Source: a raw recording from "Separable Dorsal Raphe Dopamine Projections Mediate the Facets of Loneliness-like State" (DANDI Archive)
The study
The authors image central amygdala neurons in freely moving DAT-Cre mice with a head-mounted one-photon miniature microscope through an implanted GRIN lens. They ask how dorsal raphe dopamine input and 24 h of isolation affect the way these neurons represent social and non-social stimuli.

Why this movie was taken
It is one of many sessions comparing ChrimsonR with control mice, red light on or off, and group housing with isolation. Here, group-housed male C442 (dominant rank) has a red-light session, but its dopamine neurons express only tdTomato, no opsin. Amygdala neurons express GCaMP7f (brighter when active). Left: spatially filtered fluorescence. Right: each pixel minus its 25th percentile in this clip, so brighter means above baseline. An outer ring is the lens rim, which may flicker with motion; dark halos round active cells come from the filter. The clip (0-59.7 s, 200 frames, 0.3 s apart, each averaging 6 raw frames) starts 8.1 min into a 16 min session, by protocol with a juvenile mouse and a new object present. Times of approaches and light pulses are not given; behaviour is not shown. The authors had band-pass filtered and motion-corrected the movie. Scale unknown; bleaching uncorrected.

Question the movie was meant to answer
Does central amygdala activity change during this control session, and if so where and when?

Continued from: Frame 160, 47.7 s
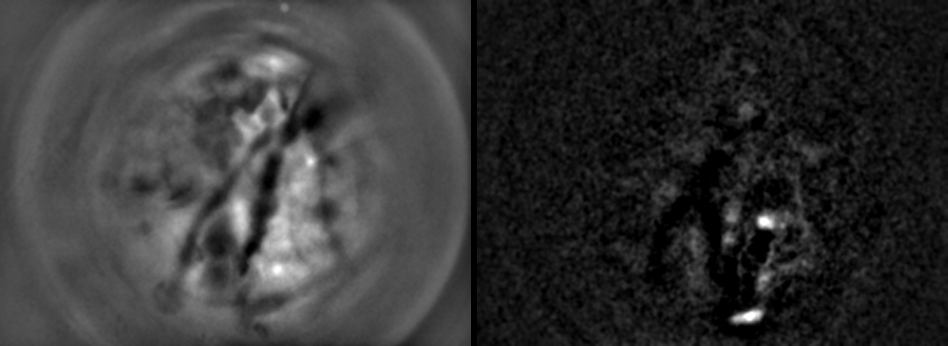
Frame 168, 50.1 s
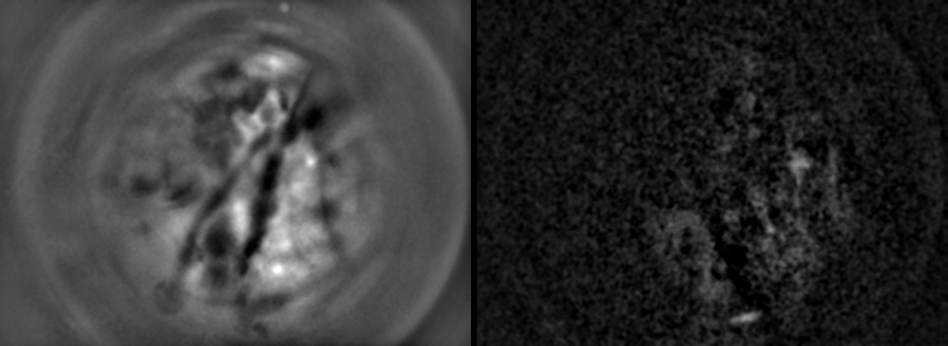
Firing winds down toward another lull. The elongated source below the main vessel's end dims in place over about 2 s but stays above baseline at 50.1 s. It outlasts the darkening along the thinner vessel, largely gone by 48.6 s, so an off-axis neuron whose firing is tapering off now looks likelier than displacement.

Across the vessel, the compact source that brightened at 47.7 s is still strong at 48.0 s and nearly lost by 48.6 s. This fits a short burst followed by calcium clearance, although the dark gap beside it reshapes at the same time. Higher in that tissue, a round source absent at 48.6 s is clear at 48.9-49.2 s and lost by 49.8 s, probably another neuron's brief burst. The thin streaks beside it, with faint lens-margin arcs, favour simultaneous movement.

A patch near the upper tip, faint at 49.8 s, is stronger at 50.1 s. Its tail and the returning streaks and vessel-side darkening leave movement as likely as firing.

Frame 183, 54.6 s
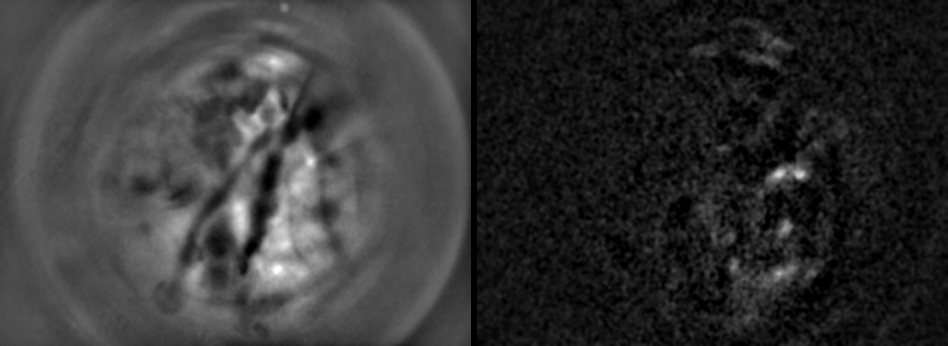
Firing stays in a lull until about 54.0 s, apart from one modest burst, then several sites in the bright tissue across the main vessel brighten together by 54.6 s. The upper-tip patch is gone by 51.0 s, too brief to separate from movement. The elongated source below the vessel's end fades slowly and is lost by 53.1 s, which supports a neuron whose firing tapered off. Meanwhile the darkening along the vessel shrinks, as expected if tissue or vessel settled back. Below and outside the upper tip, a compact source rises from 52.2 s, peaks at 52.8 s and is nearly gone by 53.7 s. It lies where one flared at 25.2 s, so a neuron firing a second short burst is likely.

At 54.6 s two touching sources just below the upper tip are brightest, with a compact one mid-tissue and a broader patch lower down. The inner of the two lies where the tip cell's brief companion was at 33 s, and the outer where the outer-side cell fired at 1.2 and 36.6 s. Two known neurons are therefore probably starting to burst together. Streaks strengthen in the uppermost tissue at the same time, but little sideways movement accompanies them; a focus change could still add to the synchrony. Whether each source decays in place should help tell firing from movement.

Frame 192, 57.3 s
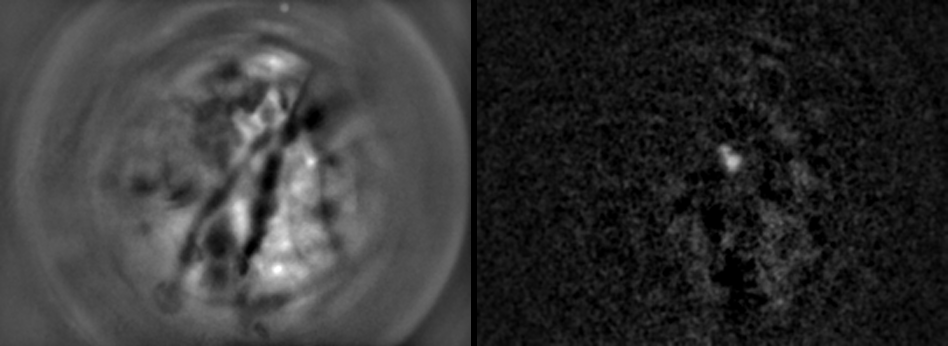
Firing narrows to one neuron below the upper tip of the tissue across the main vessel, then passes to the lower end of the branched tissue. Of the two touching sources, the inner falls by more than half by 55.2 s, as after a short burst, while the outer becomes very bright and stays so to 55.8 s. The outer source then fades in place, weak at 56.4 s and lost by 57.0 s, fitting a strong burst followed by calcium clearance.

The other sites do not share this course: the mid-tissue spot is gone by 55.2 s and the lower patch spreads and fades by 56.4 s as dark gaps shift. The near-synchrony at 54.6 s therefore probably combined two overlapping bursts at the pair with movement or weak firing elsewhere, rather than one event shared by the tissue. An elongated source along the thinner vessel, present at 55.2-55.8 s, gives way to darkening. It follows the vessel instead of the lens's circumference, so vessel movement is at least as likely as firing.

In the branched tissue, a two-lobed source builds from 56.4 to 57.3 s and holds its place. One neuron with a dendrite, or two neighbours, may be firing increasingly, although returning darkness at the main vessel's lower end leaves some movement possible.

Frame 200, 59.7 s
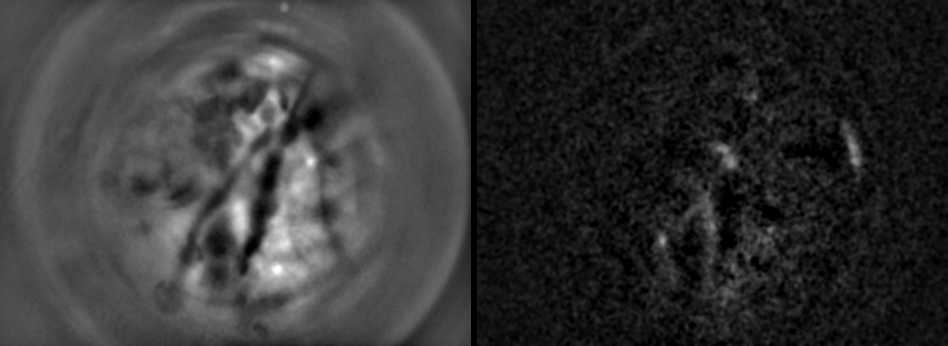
One neuron, or a touching pair, at the lower end of the branched tissue probably keeps firing, then tapers off. The two-lobed source brightens slightly to a peak at 57.9 s and dims gradually in place, still at about half its peak at 59.7 s. Darkening along the main vessel deepens at 57.6 s and is nearly gone by 58.2 s, while the source barely changes, which weakens the movement reading I left open. The larger lobe loses most of its lead by 59.7 s, which fits two cells or a soma with a dendrite clearing calcium at different rates.

At 59.4-59.7 s a curved source near the lens margin, bands in the tissue between the vessels and a spot by the thinner vessel's lower end strengthen together. The margin source runs along the lens's circumference, as off-axis neurons do, so firing is possible; the bands look more like vessel change or movement. The clip ends too soon to see whether any of them decays as calcium would.

Across this clip, central amygdala activity changes as sparse local bursts at scattered sites, overlapping about as often as chance would give, and several sites fire more than once. There is no convincing population-wide rise. With no behavioural or light timing, the causes remain unknown.

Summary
Central amygdala neurons are mostly GABAergic and, in other work, weigh stimulus salience and valence. Here GCaMP7f brightens when firing admits calcium and fades as calcium is cleared. Activity was sparse and moved between sites. One neuron beside the main vessel's lower end was active at 0 s. The mid-vessel cell fired a prolonged burst, peaking at 3 s and halving only by about 6.7 s, while short bursts elsewhere (5-7 s) came and went. Sources at the lower end fired at 8.7-14 s, then cells across the vessel at 13-15 s. A quiet spell (16.5 to about 26.5 s) was broken by short bursts across the vessel (21.9 s) and at its outer side (25.2 s). A lower pair fired at 27-31 s, then a cell across the vessel (32.4 s) and the upper tip with neighbours (33-38 s). Bursts followed at the lower vessel end (39-41 s), uppermost tissue (41-43 s), lower end again (42.6-44 s), and branched and outer tissue (44-46 s). Firing waned by 50-54 s, before bursts below the upper tip (55 s) and in the branched tissue (56.4-59.7 s). Bands and darkening along the vessels suggested movement or vascular change. The outer streaks did not: they lay along the lens's circumference and many decayed like calcium transients, as expected of neurons blurred off-axis by a GRIN lens, whose astigmatism is strong [PMC10838304].

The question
Partly. Activity does change within this minute, as local bursts at scattered sites without a convincing population-wide rise. The clearest evidence is sources that brighten and fade in place: the mid-vessel cell (1.8-9.6 s), the lower pair (26.7-32.1 s), the cells across the vessel (6.0, 21.9, 32.4 and 36.6-38.1 s), and the branched-tissue and outer cells (44.4-46.8 s). At 54.6 s two sites active earlier brightened together; wider synchrony was not convincing. The same mouse's isolated session without red light shows the same field with similar local bursts, including at the lower vessel end and upper tip, so such activity does not need the light. The movie cannot show whether the juvenile, object or light caused any burst, because their times are missing. Nor can it show a trend across the session, or establish the no-opsin comparison, from one minute of one mouse.

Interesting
1. Bursts pass from site to site, which mutual inhibition among GABAergic neurons could produce. This clip does not support that: two or more bursts overlap in 36% of frames, against 35% when burst times are shuffled. Independent sparse firing explains it. Confidence is moderate, since bursts were picked by eye and one minute is short. Repeat with single-cell traces across the session, then block local GABA-A receptors.

2. Several sites fire more than once: the cell at the main vessel's lower end (0, 8.7-13, 27-31, 42.6-44 s), the one just above it (11.4-14, 35-37, 39-41, 46 s), the outer-side cell (1.2, 36.6, 55 s), and one across the vessel (0.3, 32.4 s). These may be unusually excitable neurons or share a recurring input. Confidence is moderate to high for recurrence, low for cause, since vessel change also brightens the lower end. Extract cells across the session, align them with behaviour, and check with two-photon imaging.

3. Some neurons stay bright for seconds while others halve in under one. This could reflect sustained versus brief firing, or different indicator levels and calcium buffering. Confidence is moderate to high for the difference in duration, low for its cause. Record spikes with GCaMP7f in identified cell types, such as somatostatin or PKC-delta neurons.

